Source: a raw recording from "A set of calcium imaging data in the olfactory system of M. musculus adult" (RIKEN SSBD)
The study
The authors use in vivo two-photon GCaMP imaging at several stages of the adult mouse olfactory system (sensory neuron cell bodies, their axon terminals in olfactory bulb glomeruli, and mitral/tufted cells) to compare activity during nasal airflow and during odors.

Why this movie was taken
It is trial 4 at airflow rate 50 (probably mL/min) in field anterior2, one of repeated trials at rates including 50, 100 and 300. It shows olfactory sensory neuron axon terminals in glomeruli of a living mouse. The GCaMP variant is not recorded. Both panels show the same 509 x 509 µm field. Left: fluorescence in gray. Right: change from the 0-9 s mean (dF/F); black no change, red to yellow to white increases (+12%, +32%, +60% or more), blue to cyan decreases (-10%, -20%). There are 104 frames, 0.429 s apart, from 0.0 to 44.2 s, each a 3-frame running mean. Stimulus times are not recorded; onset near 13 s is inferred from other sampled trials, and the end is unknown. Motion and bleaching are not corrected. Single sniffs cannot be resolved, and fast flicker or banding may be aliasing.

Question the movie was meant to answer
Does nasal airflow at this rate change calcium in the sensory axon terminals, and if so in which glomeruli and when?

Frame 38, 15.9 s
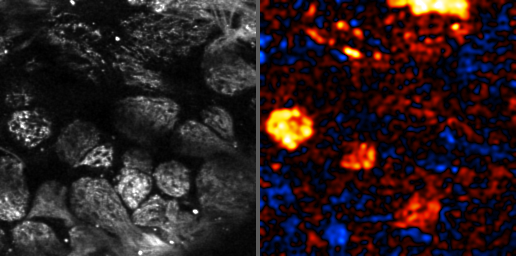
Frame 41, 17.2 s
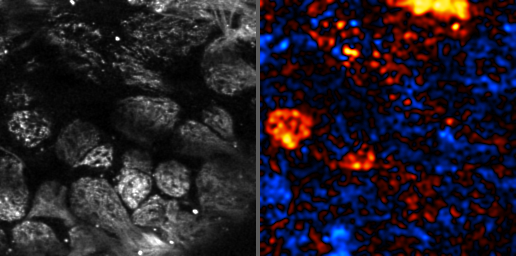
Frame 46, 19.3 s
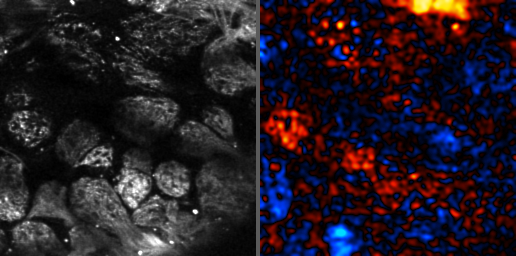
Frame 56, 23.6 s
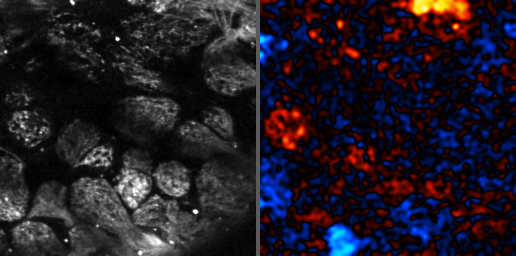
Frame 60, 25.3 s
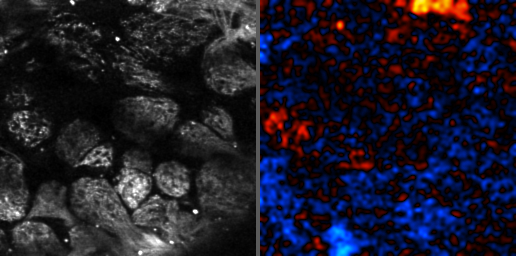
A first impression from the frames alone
One glomerulus loses calcium signal slowly during airflow and recovers as airflow ends. Frames: a decrease begins at about 15.9 s, about 2 s after the excited glomeruli switch on, deepens to about -16% near 22.5 s and returns to baseline by about 27.9 s. Notes report it in every compared trial, deeper and sooner at rate 300. Established: terminals carry GABA-B and D2 receptors that reduce calcium influx, and glomeruli show tonic activity. Inference: airflow probably suppresses tonic input there. The slow build is slower than most excitation, which may point to an inhibitory circuit, metabotropic action or reduced natural nasal input.

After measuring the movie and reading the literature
Air through the nose quiets one glomerulus
In all six trials examined, air passed through a mouse's nose made one spot of sensory nerve endings in the olfactory bulb slowly dim while others brightened, more deeply with the fastest air, and it recovered afterwards; why is untested.

Each glomerulus gathers the endings of sensory neurons that share one odorant receptor, so a change confined to one points to that receptor's neurons or to the circuit at their endings. What cannot be tested here comes first: there is no cell-body imaging, blocker, reference channel, z-stack or air-purity control. The cause is therefore open.

What is seen is solid. Airflow excites several glomeruli from about 13.7 s. One at the lower edge dims instead, to -24% at 22.7 s in this movie (about -16% on the dF/F panel), half recovered at 27.0 s, against baseline scatter of 1.5%. It dims by more than 10% on average in 6 of 6 trials; of 17 sampled regions no other does so in more than one. Mean depth is 19-20% at rate 50 (three trials), 24% at 100 (one) and 41-49% at 300 (two). Weaker dips of 5-8% occur in two other glomeruli at the lower rates.

Measured in-plane drift predicts about 0.4%. The internal pattern is kept while its contrast shrinks, and neighbours keep 91-95% of their texture. The running mean, display scaling and baseline choice cannot make a ten-second dip. A focal shift selective for one glomerulus is improbable but not excluded.

The reader read this as suppressed tonic input. Loss of resting terminal signal is well supported, since up to half the fluorescence goes. The reader's hint of slowness is also partly supported: half-depth lags excitation by 2-3 s at the lower rates and by 1.3-1.7 s at 300, and at 300 the 3 s time constant exceeds the 0.6-0.8 s off-decay of excited glomeruli. An inhibitory circuit does not follow from that. Slow washout of a ligand, a trace inhibitor in the air, altered natural sampling and direct mechanical suppression are also compatible. A low-pass of an assumed fixed airflow window follows the dip at all rates (r 0.90-0.99); a low-pass of visible excitation does worse at 50-100 (0.64-0.87) but equally well at 300. I put reduced firing in the nose at about 50% and presynaptic inhibition at 35%.

The record names no paper. The likely source, Iwata et al. 2017, was not available and may show this. The nearest paper opened, PMC13116878, reports glomerulus-specific, flow-linked basal activity; PMC7335155 reports receptor antagonism. What remains is a seconds-scale decrease during airflow in one glomerulus of presumably one mouse: a new case of a known kind.

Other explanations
1. Presynaptic GABA-B/D2 inhibition driven by excited glomeruli (about 35%). For: receptors established; lag of 1.3-3 s in all six trials; slow tau; at 300 the low-passed excitation fits at r 0.97-0.98. Against: at 50-100 that fit is weaker (0.64-0.87) and the left excited glomerulus is largely back down while the dip deepens; neighbours barely move, though silent neighbours would show no dip. The excitation sum used only four visible glomeruli, so unseen drive is not excluded.
2. Adaptation or undershoot after brief excitation (about 6%). For: left-edge and right-centre glomeruli are biphasic; small early rise at 50-100. Against: at 300 the ROI falls without a preceding rise.
3. Blood absorption, pH or other non-calcium change in GCaMP (about 5%). For: no calcium-insensitive excitation. Against: up to -54% in one glomerulus only.
4. Axial focus shift (about 3%). For: no z-stack. Against: one glomerulus only, deeper with rate, pattern kept, neighbour texture gain 0.91-0.95.
5. In-plane motion at the frame edge, or scanner, bleaching or display error (about 1%). Against: measured drift predicts about 0.4%; seen in both panels and six trials; recovers.

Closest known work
Nearest opened: PMC13116878 (passages): basal glomerular activity in awake mice is glomerulus-specific and falls with nostril plugging; some glomeruli rise or fall slightly during air or odour exchanges. Same: tonic, flow-linked activity. Differs: mixed cell types, tens of minutes, and less flow lowers activity. Left as new relative to it: a seconds-scale decrease during airflow in sensory terminals of one glomerulus, deepest at the fastest flow.
Iwata 2017 (no PMC id, not opened; cited): OSN-axon responses to airflow, cited with Carey 2009 for about 50% of glomeruli. Same: preparation and stimulus, probably same data. Differs: decreases not mentioned in the passages citing it.
PMC7335155 (passages opened): antagonism in OSN terminals and cell bodies, GABA-B/D2 weighed as alternative. Differs: odour mixtures, not air. It cites Inagaki 2020 (Cell Reports, widespread inhibition of mouse OSNs in vivo; not opened), by title the closest known kind.
PMC7378796 (passages opened): sniff-locked OSN input; no sustained OSN decrease in the passages read.
PMC5676773 (abstract only): odours inhibit fly sensory neurons by lowering constitutive receptor activity. Differs: fly, odour.
PMC8691435 (abstract only): clean air evokes glomerular patterns in honey bee.
PMC4299258 and PMC7744328 tried, not available.

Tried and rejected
My own earlier claim that the dip starts without lag at rate 300: withdrawn; with one criterion it lags 1.3-1.7 s at half-depth. Edge motion: rejected. Focus: unlikely, not excluded without a reference channel. Field-wide dip: rejected, the ring changes by -5 to +1% at 16-25 s. Early rise as a genuine first phase: undecided after surround correction (-4 to +4.5% at 50-100). Exponential fits at 50-100: tau 1.3-3.7 s traded against delay, not decisive. Low-pass of excitation versus of a fixed airflow window: the window fits better at 50-100 but not clearly at 300; correlation over one glomerulus does not identify a mechanism. The 25 px tile test overlapped the same glomerulus and was replaced by the 17-region count.
Processing: the 3-frame running mean blurs onset by about one frame (0.43 s), too little to make a dip lasting over 10 s or a lag of 1.3-3 s. Fixed contrast, gamma and black level change depth, not sign or timing; the 9 s baseline could create sign only through drift, which was at most 3.2% before onset. A single optical plane leaves axial motion open.

